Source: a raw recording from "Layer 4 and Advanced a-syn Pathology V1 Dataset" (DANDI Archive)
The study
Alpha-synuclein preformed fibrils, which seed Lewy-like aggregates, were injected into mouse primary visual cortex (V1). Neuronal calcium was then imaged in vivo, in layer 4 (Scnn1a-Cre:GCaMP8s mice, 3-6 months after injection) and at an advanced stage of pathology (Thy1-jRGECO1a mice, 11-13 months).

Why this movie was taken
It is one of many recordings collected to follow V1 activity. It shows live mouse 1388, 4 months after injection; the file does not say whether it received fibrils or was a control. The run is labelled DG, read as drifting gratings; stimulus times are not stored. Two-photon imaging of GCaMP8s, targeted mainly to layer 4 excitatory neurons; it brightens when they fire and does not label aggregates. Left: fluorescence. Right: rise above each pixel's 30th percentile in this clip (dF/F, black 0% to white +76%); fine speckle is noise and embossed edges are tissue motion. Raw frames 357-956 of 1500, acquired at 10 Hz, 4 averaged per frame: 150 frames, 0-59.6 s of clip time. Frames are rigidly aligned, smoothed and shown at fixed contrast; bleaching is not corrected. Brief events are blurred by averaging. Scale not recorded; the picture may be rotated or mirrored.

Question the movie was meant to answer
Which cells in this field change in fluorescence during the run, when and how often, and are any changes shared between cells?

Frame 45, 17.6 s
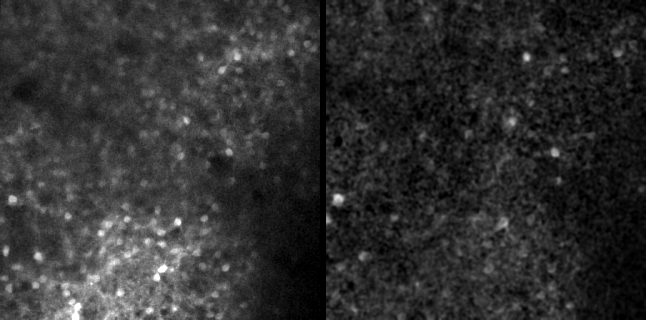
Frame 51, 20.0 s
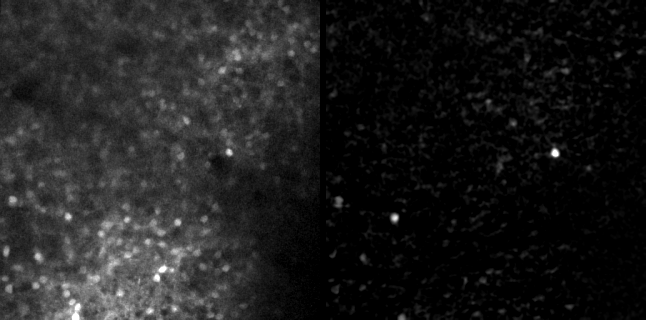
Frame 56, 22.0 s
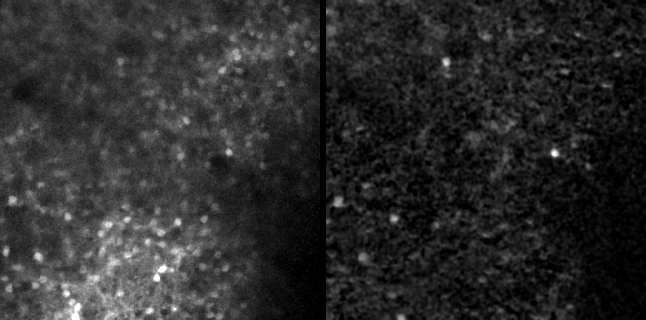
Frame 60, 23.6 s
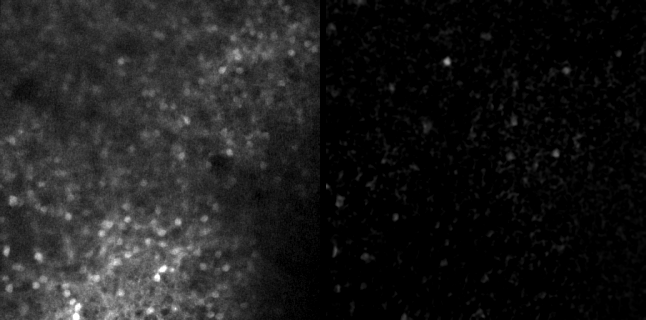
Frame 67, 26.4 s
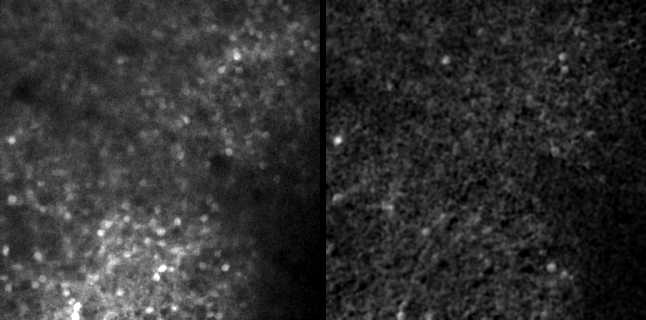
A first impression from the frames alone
A local group reappears off-beat at roughly 12 s intervals. The margin neuron and the soma touching it appear together at 16.8 s (faint), 28.8 s (clear) and 40.8 s (clear). Flank cells are obvious with them at 28.8 and 40.8 s. At 52.4 s the flank cells are raised again, with only a faint smear at the margin position. These times are about 12 s apart, three of the 4 s cycles, and fall roughly midway between broad rises. A group responding to one item of a repeating stimulus sequence, or to the offset of one, would do this; so would a slow local rhythm. The first and last cases are weak, the flank cells at 52.4 s may be an afterglow of the 48.8 s burst, and the two cells at the margin also fire at other times early in the clip.

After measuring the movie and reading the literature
Cell group fires together, not every 12 seconds
A few neighbouring visual-cortex neurons brighten together at about 28.8 and 40.4 s, and most of them again at 48.8 s, but a repeat every 12 seconds is met at only 2 of the 5 times it predicts.

Stimulus times and the full 1500-frame run were not available, so stimulus locking and the decisive full-run 12 s test could not be done. What follows is one 60 s clip.

The first reader saw a local group return off the beat every 12 s, at 16.8, 28.8, 40.8 and 52.4 s. Two of these four are clear joint events. At 28.8 s three of four main cells, and at 40.4-40.8 s all four, rise at least 3 sd above the preceding seconds. Of 135 detected cells, 11 and 10 start in these windows and 5 are shared, against 0.8 expected; one shared cell is far from the patch. The events start 0.4-0.8 s into a 4 s cycle whose broad rises mostly start at 1.6-2.8 s.

A 12 s series fits 2 of 5 predicted times. At 4.8 s none of the four cells rises. At 16.8 s the margin cell is declining; its neighbour rises, F2 marginally. At 52.4 s the flank cells stay raised but are decaying from 48.8 s, while the margin cell does rise (4.7 sd). An event the series does not predict, at 48.8 s, includes three of the four cells and 21 across the field. No cell joins all four quoted times.

The group's 12 s lag correlation is 0.06 (p about 0.4). The same measures find an injected train: tooth by tooth, 5 of 5 at 0.3 dF/F but only 1 of 5 at 0.2; the lag test needs 0.4. A weak repeat is therefore not excluded. Also against me, whole-population similarity at 12 s is borderline here (p=0.053), though that test is liberal, giving p<0.001 at 16 s in the spontaneous run. None of five other movies shows a 12 s pattern.

The files are single-plane, not projections. Averaging four raw frames blurs onsets by up to 0.4 s and cannot create a joint event, but the excerpt holds only five 12 s times, which makes an apparent series easy to assemble. Left-panel values were recovered from 8-bit display and some pixels reach white, so amplitudes may be low. Shifts at the quoted times are up to 0.35 px.

Seen: joint firing at three times. Untested: its cause. Ordinary co-activation during a stimulation run is the simplest inference. That the 4 s cycle is stimulus-driven is also inferred; the same-mouse grating run barely shows it. The nearest opened paper, PMC8376248, already describes recurring ensembles in mouse V1. Nothing here bears on synuclein: the injection status is unknown.

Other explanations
1. A stimulus item recurring every 12 s, answered unreliably. For: the items under 'against my reading'. Against: 2 of 5 times met, strong events at 48.8 s. The p=0.053 carries little weight: the same test gives p<0.001 at 16 s in the spontaneous run. About 7%.
2. Stimulus offset or other off-phase response, without 12 s periodicity. For: events in the second half of the clip start at phase 0.4-0.8 s. Against: F4 fires on-beat early and off-beat later, F2 has an onset at phase 2.0. Untestable without stimulus times; 25%, and compatible with the best explanation.
3. Slow local rhythm. Against: lag correlation 0.06. N peaks at 12 s (0.24) but more at 20 s (0.29), and such peaks are expected from the 4 s cycle. About 3%.
4. A 20 s repeat. Lag correlation 0.49, p=0.005, chosen after looking; 0.20 and 0.27 when 28-32 or 48-52 s is dropped. Not claimed.
5. Motion, neuropil or display artefact. Shifts at the quoted times are up to 0.35 px, at 52.4 s (0.15 px at 40.4 s), against a clip sd of about 0.2 px. Compact somata; neuropil weight does not matter to the lag test. About 3%.

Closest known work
Nearest, PMC8376248 (opened, passages): recurring co-active ensembles in awake mouse V1 layer 2/3, with 2 s gratings separated by random 1-5 s. Same: small groups firing together repeatedly. Differs: layer 2/3, long recordings, no fibril study. Nothing is left as new here beyond one more instance of joint firing.
PMC4537103 (opened, passages): grating flashes evoke an early and a delayed response of about 2 s in V1. Differs: brief flashes, layer 2/3.
PMC7092962 (opened, passages): drifting gratings drive many V1 neurons, more near layer 4. Differs: 6.5 s stimulus, 13 s blank.
PMC8643497 (opened, passages): higher activity and whisking-associated synchrony after striatal fibrils, in somatosensory cortex layer 2/3. Injection status of this mouse is unknown.
PMC11015011 (not opened; abstract): on- and off-ensembles in visual cortex. PMC11785254 (not opened; abstract): cortical dysfunction after synuclein seeding.

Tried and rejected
Neuropil weights 0 to 1 did not rescue 12 s. Best comb means were 0.78, 1.22, 1.15, 2.0 and 1.36 for 8, 12, 16, 20 and 24 s; longer periods average fewer teeth, so these are not compared as evidence. Whole-population similarity gave its lowest p at different lags: 12 s here (0.053), 24, 32, 20 s in three grating runs, none below 0.2 in the fourth, 16 s in the spontaneous run, so it cannot identify a stimulus order.
4 s cycle, power over median: this clip 40, other grating runs 98, 21, 17 and 7 (the 7 is the same mouse), spontaneous 5. The same-mouse grating run is barely above spontaneous, and rec_16238933 (17) has autocorrelation -0.07 at 4 s. This weakens the idea that the cycle is always stimulus-driven.

